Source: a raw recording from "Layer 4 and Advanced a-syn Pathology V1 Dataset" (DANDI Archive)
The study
Alpha-synuclein preformed fibrils, which seed Lewy-like aggregates, were injected into mouse primary visual cortex (V1). Neuronal calcium was then imaged there in vivo, in layer 4 at 3-6 months and in Thy1-jRGECO1a mice at 11-13 months.

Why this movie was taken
It is one of many runs collected to follow V1 activity at an advanced stage after injection. It was not chosen for what it shows and may be uneventful. Live Thy1-jRGECO1a mouse 1235, 12 months after injection; the file does not say whether it received fibrils or was a control. This is a spontaneous run. Two-photon imaging of jRGECO1a, a red calcium indicator in excitatory neurons that brightens when they fire; it does not label aggregates. Left: fluorescence, fixed contrast. Right: dF/F in the same field against each pixel's 30th percentile, black 0% to white +25%; fine speckle is noise and embossed edges are tissue motion. Clip 0-59.6 s, 150 frames about 0.4 s apart, each averaging 4 raw frames (1276-1875 of 3000, 10 Hz), rigidly aligned and smoothed in time and space, so brief events are blurred. Bleaching is uncorrected. Spatial scale and depth are not given; the view may be rotated or mirrored.

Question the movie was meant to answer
What spontaneous calcium activity, if any, occurs in this V1 field, where and when?

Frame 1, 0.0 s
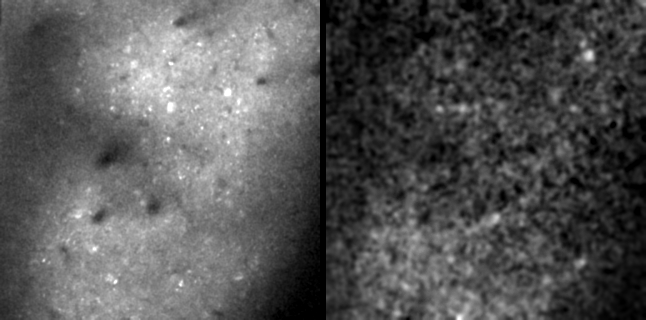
Excitatory neurons of the visual cortex carry jRGECO1a here, and most of the glow comes from neuropil, the felt of dendrites, axons and synapses packed between cell bodies. When a neuron fires, calcium enters through voltage-gated channels, binds the sensor and brightens it; pumps and exchangers then clear the calcium over a second or so. Unlabelled blood vessels probably make the dark oval gaps and the broader shaded bands. The scattered fixed bright puncta are not evidence of firing: jRGECO1a accumulates in lysosomes, where it is fluorescent but unresponsive (PMC4846379; also in Thy1 lines, PMC6181368), and lipofuscin builds up in ageing neurons. Because lysosomes lie inside cell bodies, a punctum may still sit in a neuron that can fire. They cannot be read as alpha-synuclein aggregates.

With no stimulus imposed, the run asks which cells or processes become active on their own, and whether they do so singly or together. A fibril effect cannot be judged, because this animal's treatment is unknown.

At the outset shared activity is already moderate: neuropil stands about 6% above its baseline over most of the field and about 10% past the two small vessel gaps. Few single structures stand out. One short, slanting structure near the centre, shaped like a stretch of dendrite, is weakly raised, and compact spots lie apart from it near the field's edge. The raised neuropil could be shared input or slow drift and bleaching. Later frames must show whether these signals decay like calcium transients.

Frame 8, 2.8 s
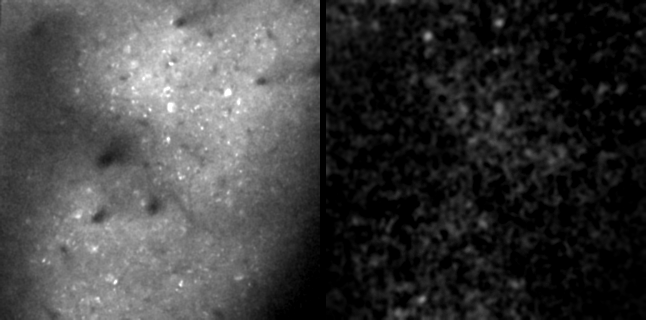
The cortical network produces a brief, shared burst of activity here, then falls nearly silent. The slanting dendrite-like stretch fades within about a second, and the raised neuropil dips with it, which favours a decaying calcium signal over slow drift or bleaching. One compact spot near the dim margin instead strengthens until 1.2 s before it fades.

By 1.6 s neuropil has brightened again, by about 11% in the densely labelled patch and 7–8% elsewhere. The shaded band and dark gaps rise in almost the same proportion, so they are not quiet; light from surrounding neuropil spreads into vessels, as measured in V1 (PMC5519560). The burst holds to 2.0 s and is mostly gone by 2.8 s. Many dendrites and axons probably received or carried a common volley, as in spontaneous up-states or arousal-linked activity elsewhere. The fixed puncta do not shift, so tissue motion is a weaker explanation.

The clearest single event is a structure near the dense patch's outer edge, which peaks at 1.6 s about 27% above its surroundings. It is a ring with a dark centre, as expected of a cell body whose nucleus excludes the sensor (these mice carry a nuclear-export form, PMC6181368), so it is probably a soma firing. Smaller spots near the same edge outlast the burst. No sweep direction is resolved.

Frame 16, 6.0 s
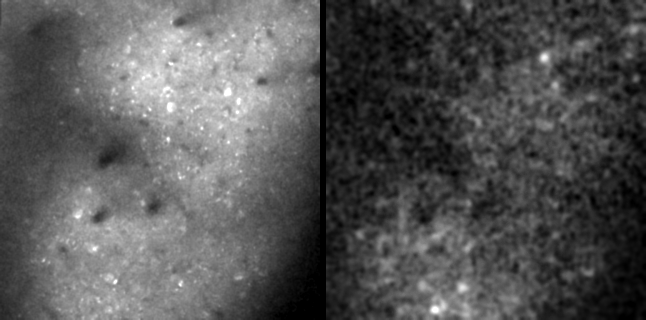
Activity dips to its lowest level so far, then the network rebuilds it over about three seconds, more slowly than the earlier burst. At 3.2 s the neuropil on one side of the shaded vessel band is at or below baseline, while the tissue across the band, around and beyond the two small vessel gaps, stays about 3–4% above it. These patches therefore do not always rise and fall together, perhaps because they receive partly different inputs. A uniform brightness change would not produce this split, and the fixed puncta keep their positions and contrast, so tilt is less likely too.

Two structures near those gaps become active. The smaller peaks at 4.0 s and is gone by 4.8 s, a probable brief calcium transient. Its neighbour is broader and blurred, peaks near 4.8 s and fades slowly, still faint at 6.0 s; it may be a cell body or dendrite lying out of focus that keeps spiking.

By 5.6–6.0 s neuropil in both patches has risen, and a new compact spot in the previously silent one lights in place. Local firing probably rides on a renewed shared input. No travelling wave is resolved.

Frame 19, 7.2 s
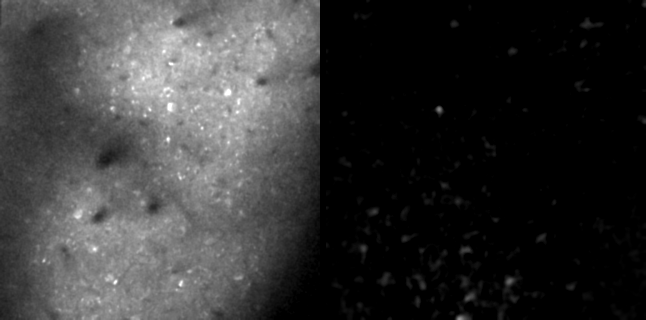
The shared activity peaks near 6.4 s and then ends unevenly. Neuropil around and beyond the two small vessel gaps brightens most, to about 12% against 7% in the densely labelled patch. At 6.8 s it still stands near 7%, while the patch has dropped to about 2%. That again suggests partly separate inputs to the two patches.

Compact structures take turns: the spot lit at 6.0 s in the dense patch halves by 6.4 s, when another brightens at the site near the edge that was active at the start. Beyond the gaps, several flare at 6.4 s and two remain bright at 6.8 s. This staggering fits individual cell bodies or dendrites firing within a common active period.

By 7.2 s almost the whole field has fallen below baseline. The drop is fast, but jRGECO1a in Thy1 lines halves within 0.11–0.18 s after visual responses end (PMC6181368), so loss of input and calcium clearance could produce it. The fixed puncta neither move nor lose brightness in step with the neuropil, so a focus or brightness shift is not needed. One spot, at the edge of the dense patch, outlasts the drop. It sits on a fixed bright punctum but brightens by about a quarter while other puncta do not, so it is probably a cell body containing lysosomes.

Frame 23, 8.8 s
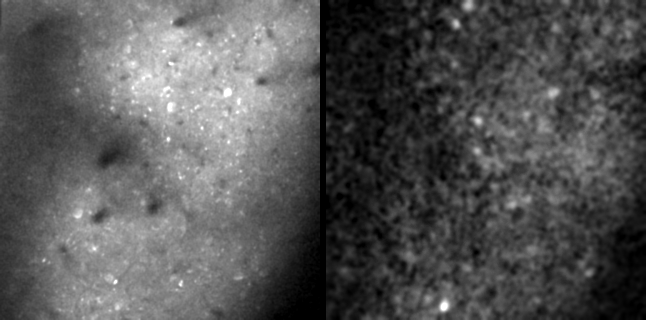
The network stays nearly silent to 7.6 s, then recruits broadly over about a second. One compact structure becomes active first: beside a small vessel gap at the edge of the densely labelled patch, it brightens while the neuropil is still below baseline, peaks at 8.0 s about 19% above its surroundings and is gone by 8.8 s. Its rounded form, also visible in raw fluorescence, suggests a cell body, and its rise and fall fits a calcium transient in it. Local firing therefore need not ride on a shared swell, as I suggested earlier.

Neuropil beyond the dense patch, on the side away from the shaded band, returns to baseline at 8.0 s and leads slightly. By 8.8 s it stands near 9%, and the patch and the tissue past the vessel gaps near 7%, probably through renewed common input. The lead is about 0.1–0.2 s, shorter than the interval between frames, so it could be spread or simply unequal strength.

Other compact structures light by 8.4 s and persist, including a strong one near the field's edge beyond the vessel gaps. Another coincides with a large fixed punctum and shows little independent rise, so its firing is less certain.

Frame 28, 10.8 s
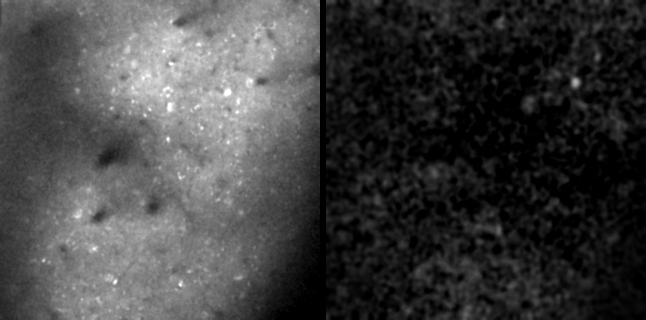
The shared swell winds down in stages, and activity shrinks to a few isolated structures. Neuropil in and around the dense patch holds at about 6% to 9.2 s, halves by 9.6 s and is within about 1% of baseline by 10.4 s. This graded fading fits waning input and calcium clearance. Tissue past the vessel gaps dims by 9.6 s, then recovers weakly to 4–5% at 10.0–10.4 s while the dense patch keeps falling. That opposition argues against a uniform brightness change and strengthens the case for partly separate inputs.

Two structures peak at 9.2 s. The stronger is the ring-shaped cell body near the patch's outer edge that fired at 1.6 s; the other lies inside the patch. Both are gone or nearly so by 10.0 s, probable calcium transients in separate neurons. Near the edge past the gaps, the active spot fades as a neighbour takes over until about 10.4 s.

By 10.8 s a spot lights beside a small dark gap amid quiet neuropil. It is the same structure that fired at 8.0 s, so a single neuron is probably firing again. A fainter, broader body nearby, already weakly active at 10.4 s, fades soon after.

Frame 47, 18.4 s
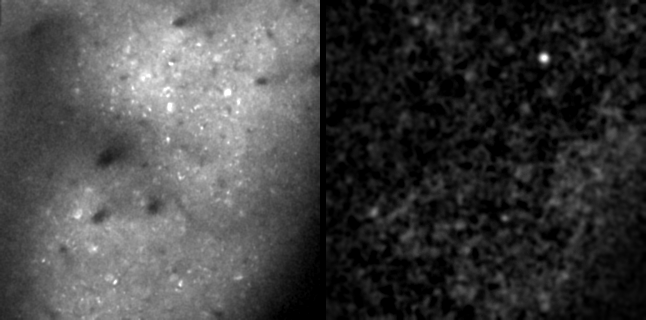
The network falls nearly silent, recruits in an uneven swell and quietens, while single neurons keep firing. The structure beside the small dark gap gives its strongest transient at 11.2–11.6 s, about 28% above its surroundings, is silent relative to them at 12.4–14.0 s, and fires again, more weakly, at 14.4–16.4 s. Its gap is therefore a real pause, not masking by the field-wide drop. It is probably one cell body firing repeatedly.

After almost the whole field sinks to 12.8–13.2 s, a new swell begins at 14.8 s beyond the gaps and on the flank away from the shaded band, behind a long oblique border. It strengthens on the flank at 15.2–15.6 s, to about 8%, and reaches the dense patch, at about 4%, by 16.0 s. This could be an active territory recruiting its neighbour; the fixed puncta keep their contrast, which makes tilt a weaker explanation, but one ragged progression does not establish a travelling wave. By 17.2 s only faint activity is left, around and beyond the gaps.

At 17.6 s the dense-patch structure active at 6.0 s lights again and peaks at 18.0–18.4 s, as strongly as the 11.2 s event. Neuropil is quiet at its onset, so this is probably a burst of spikes in one neuron. Weak neuropil activity is returning mainly toward the far edge.

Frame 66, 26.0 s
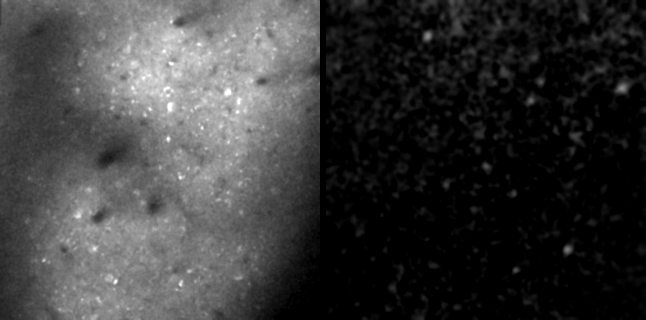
The cortical network gives one modest swell, then loses its shared activity in uneven steps, while single structures keep firing briefly. Neuropil peaks at 18.8 s, at about 7% on the flank and 3–6% elsewhere. The strong signal in the dense patch is almost gone by 19.2 s, as expected when calcium clears after a short burst, and flickers weakly at 19.6–20.8 s. Two adjacent spots past the vessel gaps, possibly one stretch of dendrite, are active at 19.2–20.4 s and leave only a trace by 20.8 s.

Most of the field then sinks below baseline. Residual activity lies toward the far edge from the shaded band at 22.4 s, switches to the band side and past the gaps at 23.6 s, and almost vanishes by 24.8 s. The fixed puncta and vessel gaps do not change through this alternation, so partly separate inputs remain a fair explanation and a focus shift is not supported.

Two isolated transients give cleaner evidence of local firing. One structure on the flank peaks at 21.6 s, about 23% above quiet surroundings, and is gone by 22.8 s. Another, in the dense patch, does the same at 25.2–25.6 s. The structure beside the patch that was active around 20 s is active again by 25.6 s. At 26.0 s weak neuropil signal returns in and around the dense patch.

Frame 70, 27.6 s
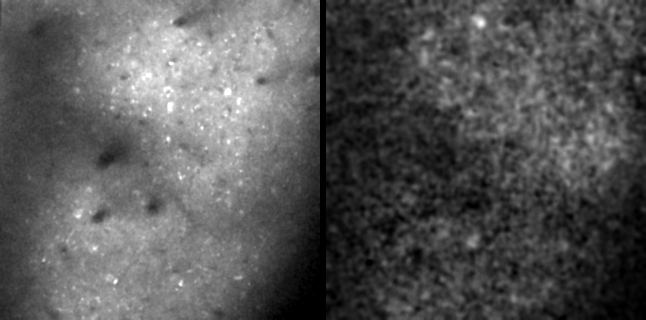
The cortical network comes out of near-silence and recruits almost the whole field within about a second. Single structures act first: a compact spot at the dense patch's border peaks at 26.4 s and is nearly gone by 26.8 s, a probable calcium transient, although a small fixed punctum lies close by. Several weak spots also flicker at 26.4–26.8 s on the flank away from the shaded band.

Neuropil in the dense patch and on the flank brightens together, reaching 3–4% by 27.2 s and 8–9% by 27.6 s. Tissue past the vessel gaps and along the shaded band follows about 0.1–0.2 s later and more weakly, at 5–6%. The flank therefore does not lead; a common volley reaching the dense side more strongly or slightly earlier fits better, and no wavefront is resolved.

Near the dense patch's outer edge, one structure appears at 26.8 s, strengthens by 27.2 s and stays lit, probably from sustained or repeated spiking. A neighbour bright at 27.2 s has faded into the raised neuropil.

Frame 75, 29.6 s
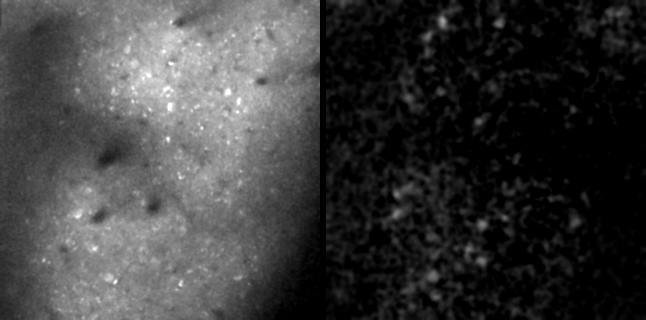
The recruited network peaks near 28.0 s, at about 10% above baseline in the dense patch, while the tissue past the vessel gaps catches up at about 9%, and then falls to silence. Neuropil dims gradually to 28.8 s, then drops sharply: by 29.2 s the dense patch and the flank away from the shaded band have fallen to about 3%, while the tissue past the gaps and along the band still stands at 6–7%. By 29.6 s the flank is the most silent, and weak signal persists around and beyond the gaps. Input to the flank and dense patch may simply end sooner; the sensor is fast enough to follow such a drop. Some puncta alter their contrast at 28.4–28.8 s, so slight motion may add to it.

Single structures fire on separate schedules within the swell. A compact one near the field's far edge, past the gaps, lights at 27.6–28.0 s, peaks at 28.4 s and is nearly gone by 29.6 s. Another, just beyond the dense patch, is brightest at 28.4–28.8 s and then fades. Both probably report brief spiking in cell bodies or dendrites, followed by calcium clearance. Two spots beside a vessel gap outlast the drop, but at least one lies on fixed bright material, so motion could explain it.

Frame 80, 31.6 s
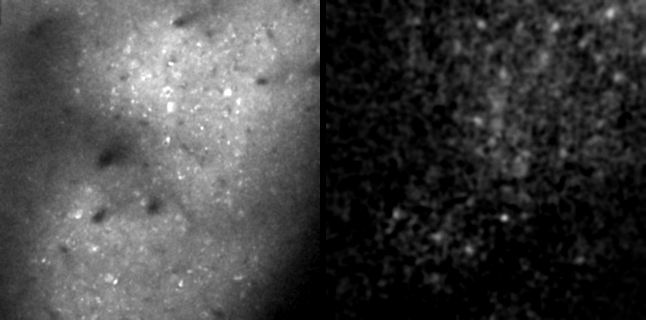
The network recruits again within about a second, and one compact structure gives an especially strong transient. It lies just past a small vessel gap, is faint at 29.6 s, climbs through 30.0 s, peaks at 30.4–30.8 s about 29% above its surroundings and is nearly gone by 31.6 s. In raw fluorescence it is a crescent around a darker centre, as expected of a cell body whose nucleus excludes the sensor, so this is probably a burst of spikes in one soma, followed by calcium clearance. A close neighbour, already active by 28.8 s, strengthens with it but stays active to 31.6 s, so the two are not simply one shared signal.

Neuropil rises across most of the field by 30.4 s, to about 7% on the flank away from the shaded band, the most silent area at 29.6 s, and 3–5% elsewhere. At 31.2 s the band side and the tissue past the gaps fall below baseline, while the flank and dense patch stay slightly above it. By 31.6 s the dense patch and the tissue beside it have recovered to about 5%, but the tissue past the gaps has only reached baseline. Partly separate inputs could do this. Some puncta change contrast at 30.8–31.2 s, so slight motion may contribute.

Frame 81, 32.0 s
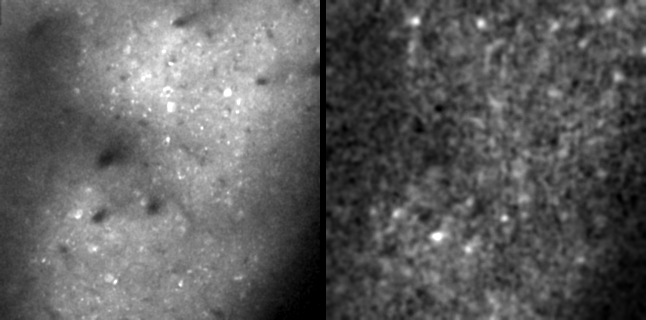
The network recruits tissue on both sides of the vessel gaps in a single step. Neuropil past the gaps, at baseline at 31.6 s, now stands about 9% above it, matching the dense patch and the flank, so the dense side no longer stands out. The shaded band and the dark gaps rise just as much in proportion, about 8–10%. A renewed common volley could do this, with light from active neuropil spreading into the shadowed tissue. The fixed puncta do not brighten with the field, which argues against a change in overall brightness.

Single structures fire on top of it. One beyond the gaps, weakly active at 31.6 s, becomes the strongest in the field, about 20% above the rise around it. It is broad and blurred and occupies the site active at 4.4–4.8 s, so it is probably the same neuron, slightly out of focus, adding spikes faster than calcium is cleared. A neighbour barely changes as its surroundings brighten, so its own signal may be fading. At the dense patch's band-side border, another compact structure lights above a faint short streak, possibly its dendrite, while spots on the flank weaken.

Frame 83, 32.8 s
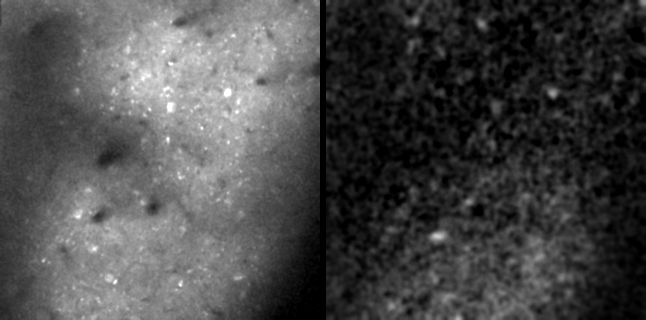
The shared activity fades unevenly. Neuropil in the dense patch dims from about 9% to 6% by 32.4 s and 2% by 32.8 s, and the shaded band also ends near 2%. The flank holds at 8% to 32.4 s and still stands near 5%, while tissue beyond the vessel gaps peaks later, near 11% at 32.4 s, and remains at 7%. Input to the dense patch probably ends first. Its second step is steep, but within reach of a sensor that halves in well under 0.2 s in these lines (PMC6181368), and the fixed puncta stay as they were, so tilt or focus motion is not needed to explain it.

The strongly active structure beyond the gaps holds through 32.4 s and only weakens by 32.8 s, fitting a spike burst followed by clearance in one neuron. Its neighbour, which I suspected was fading, is nearly gone by 32.4 s. The structure at the dense patch's band-side border and its streak persist to 32.4 s, then decline together, consistent with connected parts of one neuron. A flank spot peaks at 32.4 s against falling neuropil, but it lies on a large fixed punctum, so its firing is uncertain.

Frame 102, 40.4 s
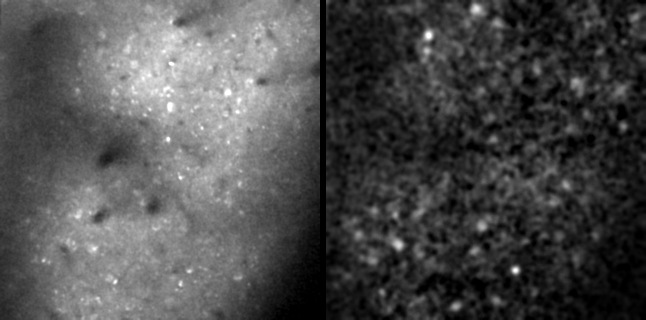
The network stays almost silent for about five and a half seconds, from 33.6 to 39.2 s, the longest lull so far in this clip, and single structures provide the clearest activity. Neuropil leaves only weak patches: on the dense patch's flank at 34.0 s, past the vessel gaps at 34.8–36.4 s, near the far edge at 36.8–37.2 s. One compact structure past the gaps is bright at 33.6–34.4 s. Another, slightly elongated, stands alone at 36.8–37.2 s and is gone by 38.0 s, probably a brief calcium transient in a cell body or dendrite.

The lull ends abruptly. A round structure at the dense patch's band-side border lights at 39.2 s and peaks at 40.0 s about 46% above its surroundings, the strongest transient so far; it is already fading at 40.4 s. Its size and rounded outline suggest a cell body firing a spike burst. Neuropil rises with it, to about 7% over the dense patch, flank and far side by 40.0 s, and several other compact structures light in the same second. From 39.6 s the fine pattern of fixed puncta changes slightly, so the tissue has moved a little. Some faint spots may therefore have shifted into view, but the border structure fired at this site before while the tissue was still.

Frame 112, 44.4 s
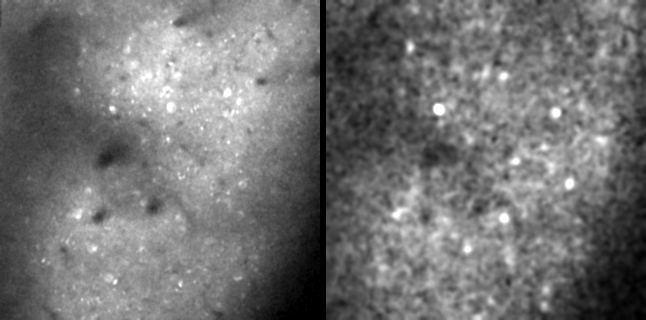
The cortical network enters its busiest stretch so far: about twenty compact structures give clear transients within four seconds, one after another and scattered across the field, where earlier ones came singly. The strongest reach 30–50% above their surroundings: one toward the dim margin at 41.6 s, one past the vessel gaps at 42.0 s, then two on the flank that peak at 43.2 s while neuropil is nearly silent and fade by 44.4 s. Many are round, and one flank structure shows a ring with lysosome-like puncta inside, so most are probably cell bodies.

Several are neurons seen before. The band-side border structure fires again at 42.0–43.6 s, the one beside the small dark gap at 43.2–43.6 s, and a new strong signal at 44.4 s rises at the site that outlasted the drop at 7.2 s. Their return favours firing. The tissue also jitters, by a small fraction of a cell's width, and puncta alter their contrast, so some weaker spots may be motion. A body movement with arousal could explain both; V1 responses increase with locomotion (PMC3661981), but behaviour was not recorded here.

Neuropil rises to 9% in the dense patch at 42.0 s, sinks by 43.2 s, and reaches 14–16% by 44.4 s, the strongest swell so far. The shaded band and largest gap rise equally, so they do not distinguish common input from other causes.

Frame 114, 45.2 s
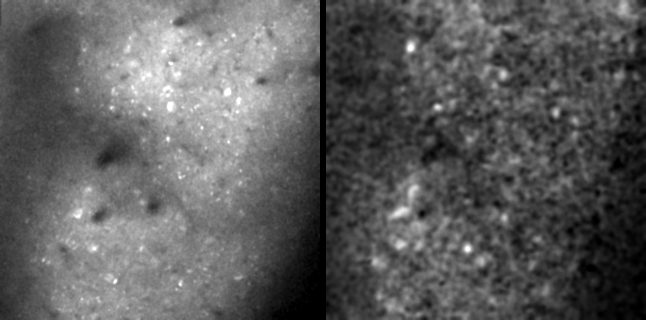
The network's broad swell wanes by about 40% within 0.8 s, while its active structures shut down on separate schedules. Neuropil on the flank away from the shaded band falls fastest, from 16% to 11% by 44.8 s. By 45.2 s signal of 7–10% remains everywhere, most along the band and past the vessel gaps. Waning common input and calcium clearance explain this without a collapse.

The strong structure where the dense patch meets the band weakens by 44.8 s and is nearly gone by 45.2 s, also in raw fluorescence. It spreads around its fixed punctum to the size of a cell body, so it is probably a soma containing lysosomes that fired a short spike burst. One flank structure has largely faded by 44.8 s, whereas another nearer the gaps stays bright until then and drops afterwards. A spot past the gaps persists, and one along the band strengthens to 44.8 s and stays strong, probably reflecting continued spiking. Two elongated signals beside a small gap also outlast the swell, but they overlie fixed bright material while the tissue is still displaced, so motion probably shapes them.

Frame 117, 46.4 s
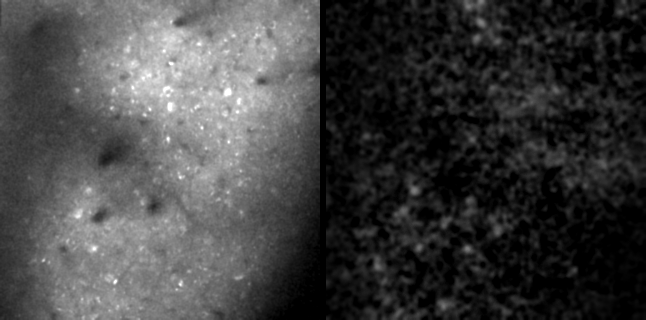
The cortical network keeps winding down, at a nearly steady pace. Neuropil falls from 7–9% at 45.6 s to about 5% at 46.0 s and 2–3% at 46.4 s, still just above baseline almost everywhere, the shaded band included. This gradual loss fits waning input and calcium clearance.

Over the same second the fixed puncta and small dark gaps return to the appearance they had before the busy stretch, so the tissue is settling back into place. The end of the dense run of single-cell transients coincides with this. A movement or arousal episode ending could explain both, though nothing here records the animal's behaviour.

The spot past the gaps shines steadily to 45.6 s, then weakens over the next two frames, as expected if spiking stops and calcium is cleared. The one along the band fades earlier, roughly halving by 45.6 s and almost gone by 46.4 s. Of the two elongated signals beside the small gap, the one nearest it weakens first while the other shrinks to a compact remnant. Because they lie on fixed bright material and fade as the tissue realigns, motion is at least part of their signal.

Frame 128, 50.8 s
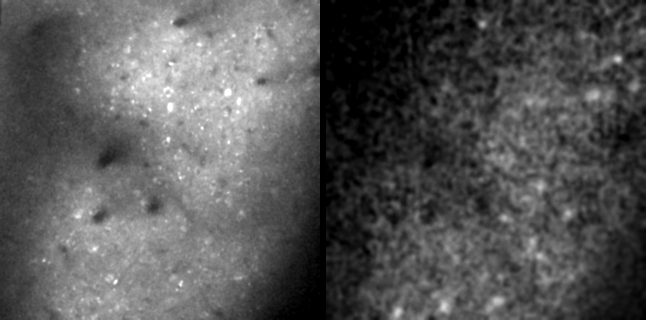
The cortical network nearly blacks out twice, recovers modestly between, and then recruits broadly. At 47.2 s neuropil is 2–7% below baseline, vessel gaps included. It returns to 4–7% above baseline at 48.0 s, then falls to about 5–7% below it at 49.2 s, one of the quietest moments so far. The fixed puncta keep their brightness and position through both drops, so a focus or brightness shift does not explain them well. The baseline itself includes ongoing activity, so these troughs probably show the network's input falling silent together.

Two compact structures, one beside a vessel gap and one near the edge past the gaps, stay active from about 48.4 to 50.4 s, through the second blackout, at 11–20% above their surroundings. The first is a site active at 30–32 s and 44.4 s. These are probably neurons spiking repeatedly without shared drive. Two other survivors lie on or beside fixed bright puncta, so their firing is uncertain.

At 50.0 s the field is still slightly below baseline. By 50.8 s neuropil stands at 9–10% on the flank and past the gaps, 7% in the dense patch and 4–5% along the shaded band. This uneven strength fits common input reaching some tissue more than the rest. All regions rise within about 0.1 s of each other, so no order is resolved.

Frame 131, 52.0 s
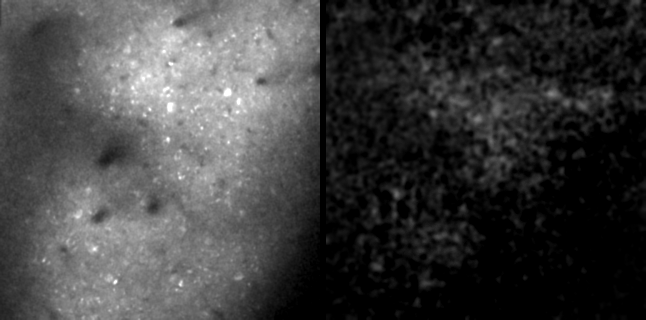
The network's swell holds to 51.2 s, then fades very unevenly. Neuropil on the flank away from the shaded band and past the gaps drops from 8–9% to below 3% by 51.6 s and to just below baseline by 52.0 s, so the areas strongest at 50.8 s become the most silent. The dense patch falls only from 8% to about 6% and then 4%, and weak signal remains near the vessel gaps. Waning input to one territory before the other could produce this. The silent region has a broad oblique border that cuts across the tissue, and the dim margin of the field falls with it, so tilt or shading remains possible. However, the fixed puncta and gaps do not change, which makes motion the weaker explanation.

Single structures give better evidence of firing. One near the far edge past the gaps, at a site active at 8.8 s, peaks at 51.2 s, is weaker at 51.6 s and then disappears, fitting a brief calcium transient. Two adjacent spots toward the flank persist to 51.2 s and vanish by 51.6 s. Two spots beside the dense patch at 52.0 s coincide with fixed bright puncta, so motion could produce them.

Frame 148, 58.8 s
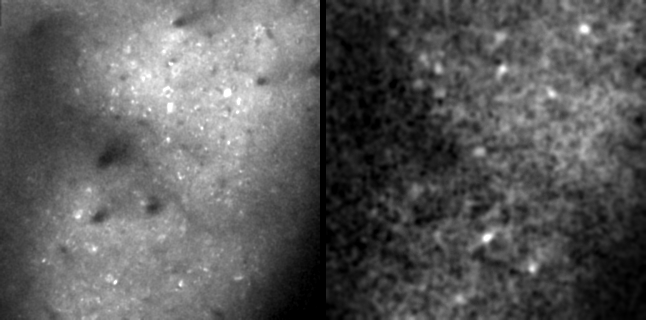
The cortical network keeps a moderate shared level, passes through a lull and then recruits broadly, while one structure fires through most of it. Just past a small vessel gap, the broad, blurred structure active at 4.4–4.8 and 32.0 s is absent at 52.0 s, strong at 52.8–53.2 s, weaker at 54.0–55.2 s and faint by 56.0 s. It outlasts most of the surrounding neuropil, so one neuron, slightly out of focus, probably kept spiking at a falling rate while calcium was cleared. A string of small structures also lights along one oblique line from the dense patch toward the flank at 52.4–53.6 s; some lie on fixed puncta.

Neuropil stays near 5% to 53.6 s and reaches baseline at 55.6 s. It returns on the flank at 56.4 s, then mostly past the gaps at 57.2–57.6 s, where several small spots flicker. By 58.8 s it stands near 10% on the flank and dense patch, 7% past the gaps and 4% along the shaded band. Common input of unequal strength fits. An elongated structure past the gaps lights without an obvious fixed punctum beneath it, perhaps a firing dendrite. Two flank spots coincide with fixed bright material, and some puncta look slightly altered by 58.4–58.8 s, so motion could explain those.

